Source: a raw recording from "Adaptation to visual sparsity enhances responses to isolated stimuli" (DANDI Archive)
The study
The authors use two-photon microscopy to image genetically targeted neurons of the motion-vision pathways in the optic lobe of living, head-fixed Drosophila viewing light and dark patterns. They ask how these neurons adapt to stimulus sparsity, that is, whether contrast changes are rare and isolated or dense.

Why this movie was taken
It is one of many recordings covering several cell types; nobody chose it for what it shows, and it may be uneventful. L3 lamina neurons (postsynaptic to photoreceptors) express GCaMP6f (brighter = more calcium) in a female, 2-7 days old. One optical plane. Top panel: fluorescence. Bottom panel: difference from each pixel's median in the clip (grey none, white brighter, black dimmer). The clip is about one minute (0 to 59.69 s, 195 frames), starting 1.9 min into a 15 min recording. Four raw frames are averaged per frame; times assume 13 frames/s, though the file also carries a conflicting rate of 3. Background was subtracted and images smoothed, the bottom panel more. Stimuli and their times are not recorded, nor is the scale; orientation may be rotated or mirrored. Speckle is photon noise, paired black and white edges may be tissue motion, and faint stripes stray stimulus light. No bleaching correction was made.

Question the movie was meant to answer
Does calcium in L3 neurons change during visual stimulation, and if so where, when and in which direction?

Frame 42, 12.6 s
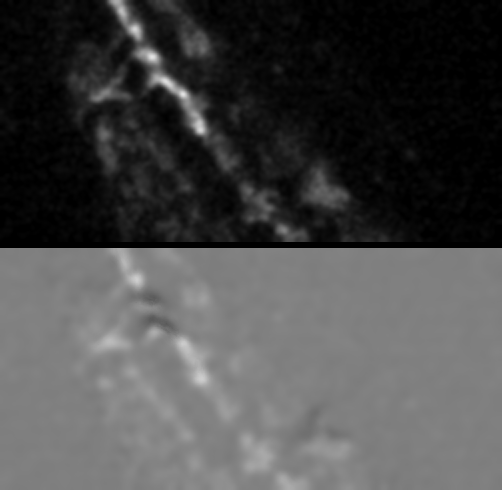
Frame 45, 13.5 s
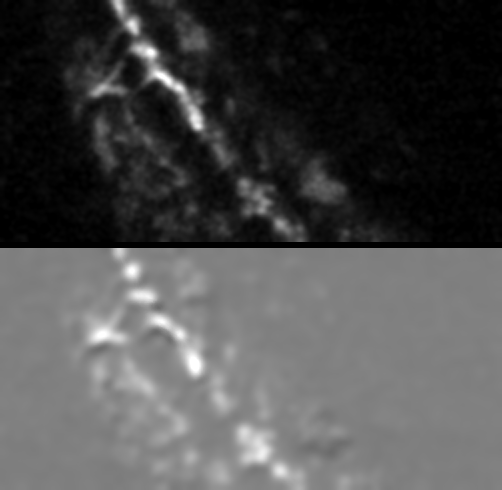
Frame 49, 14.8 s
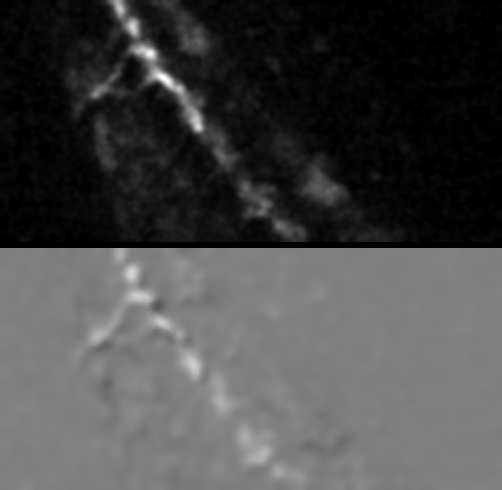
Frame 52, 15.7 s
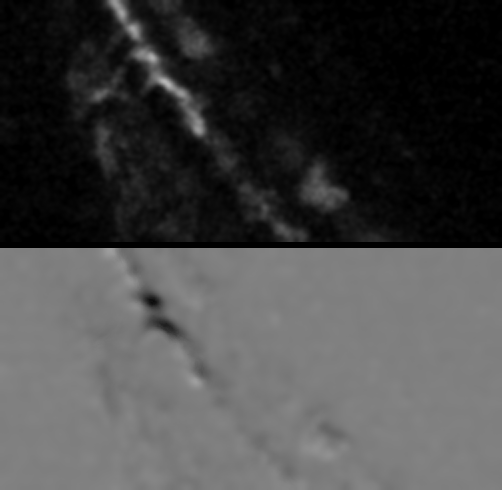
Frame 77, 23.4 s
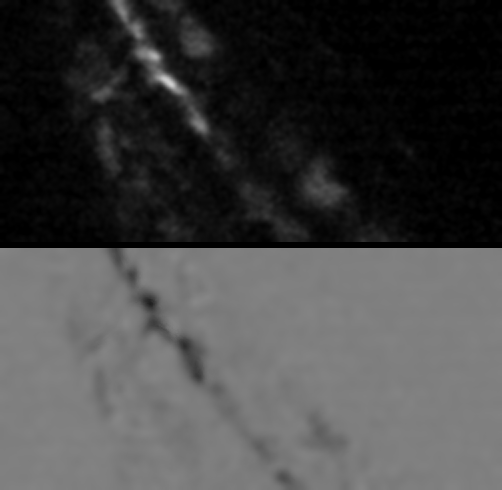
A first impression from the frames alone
A high, fluctuating calcium level ends in one shared step within about 1.5 s. Seen: for about 14 s the processes sit well above their one-minute medians with fast dips. Between about 14.2 and 15.7 s all of them fall to or below the median, and the earlier level does not return in the next 38 s. The large patch changes little and does not blur. Inference: the step is too shared and abrupt for bleaching, and no sustained change in brain position accompanies it. L3 is known to depolarize in dim light, so a switch to brighter or sparser stimulation would fit. A change of state or a stimulus-block boundary would be directly relevant to the study.

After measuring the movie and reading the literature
L3 calcium drops together under steady screen light
In one event in one fly, nearly all the labelled L3 nerve processes lost about a quarter to a half of their calcium signal within about 1.5 seconds without a detectable change in the screen light leaking into the image, which argues against the whole screen getting brighter but leaves the cause untested.

Two tests that would name the cause cannot be run: there is no stimulus log and no record of behaviour. The claim kept is one event in one fly.

L3 neurons receive directly from photoreceptors, and their sustained calcium is high in the dark. For the first 14 s of this clip the L3 processes sit high, with fast dips. From 14.2 to about 15.5 s they fall together: 128 of 150 bright tiles lose at least 20%, and 2 rise. Regions of the processes lose 27-54%, the large patch 6%. Six tested process regions hardly reach the earlier level again until about 57 s (0-3 of 131 frames); the band middle, not in that test, did so briefly near 30 s. The upper band then recovers fully and the far band partly. The first reader's observation is confirmed.

Processing does not explain it. Averaging four frames cannot create a lasting step; subtracting one background value per frame would move the patch by the same amount as the band, which it did not; the excerpt's median affects only the lower panel. Position does not jump and there are no duplicate frames. A slight depth shift is not excluded: both patches become a little sharper and the far band a little less sharp.

The reader proposed brighter or sparser stimulation. Leaked screen light leaves photon noise in the empty background even after mean subtraction. That noise rises at screen onset in both control movies, one L3 and one L1 (variance +93 and +62), and L3 calcium falls with it in the L3 fly. Here it changes by -6 (95% CI -20 to +6), and row stripes stay at the level those movies show with a lit screen. The main movie has no dark period for its own calibration. A whole-screen brightening is unlikely; a local one is not excluded.

A change from dense to sparse pattern or grey fits best, at 0.4. Before the step the fluctuations are symmetric; afterwards most regions show upward transients. Against it, the left object does not change in skew, autocorrelation changes in the patch too, and stray light is no more variable before the step than after. A state change is the main rival.

Neither of the two other L3 movies repeats a lasting step at unchanged screen light. One steps with the screen; the other shows a brief shared drop without a stray-light change.

The source abstract reports sparsity-dependent responses but no baseline step; its full text was not available. The nearest opened paper, PMC8967382, ties L3 level to luminance. What is left as new is a single lasting L3 step without a detected change in whole-screen light.

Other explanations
1. Internal or neuromodulatory state change, 0.2. For: shared, roughly multiplicative; whole-frame shifts more variable before than just after. Against: patch jitter equal (sd 0.71, 0.69). Behaviour not recorded; untested.

2. Local pattern change in the imaged visual field, up to 0.2, counted within the 0.6. Stray light reports the whole screen only, so this is not excluded. Against: all parts of the band fall together.

3. Small depth shift, motion, laser or detector change, 0.1. For: patch sharpness rises from 0.129 to 0.143 and upper-patch from 0.127 to 0.139, while far-band sharpness falls from 0.196 to 0.181; loss of surrounding haze could also do this. Against: patch brightness -6%, background unchanged, image correlation 0.95, and the later brightenings, at about 30, 38 and 58 s, map like the step (r 0.82-0.83).

4. Whole-screen dim-to-bright switch, 0.05. L3 does fall at light onset in rec_16123915, but the stray-light test is negative here.

5. Bleaching, under 0.01: too abrupt; partly reversed.

Remainder about 0.05.

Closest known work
Nearest opened: PMC8967382 (passages). L3 gives sustained calcium responses to OFF steps, strongest at the darkest luminance, with little adaptation. Same: cell type and sustained levels that move in steps. Differs: luminance changed there; here no change of stray light was detected. Left as new: one lasting L3 step without a detected change in whole-screen light, cause unknown.

PMC7485980 (passages opened): bath serotonin raises basal calcium in L1/L2. Differs: other cells, drug, gradual rise.

PMC3411070 (not opened; search abstract): octopamine modulates contrast sensitivity of downstream motion neurons.

PMC11450186 (not opened; search abstract): luminance gain control in transmedullary neurons.

Source paper: abstract only.

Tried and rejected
Whole-screen brightening: disfavoured by stray-light noise and stripes, with two positive controls in other flies. Plain background mean as stimulus readout: unsuitable, since background was subtracted per frame and scattered fluorescence enters it. In the main movie the noise measure is independent of tissue brightness (r 0.00 with the far band); in Mi1 it is not. Event-map correlations in a check were misprinted by a coding slip; a check gives the full matrix (0.79-0.90; step against events 0.82-0.83). Autocorrelation as evidence of a dense-to-sparse switch: dropped, because the patch changes too. Order of fall among regions: about one frame, not interpreted.

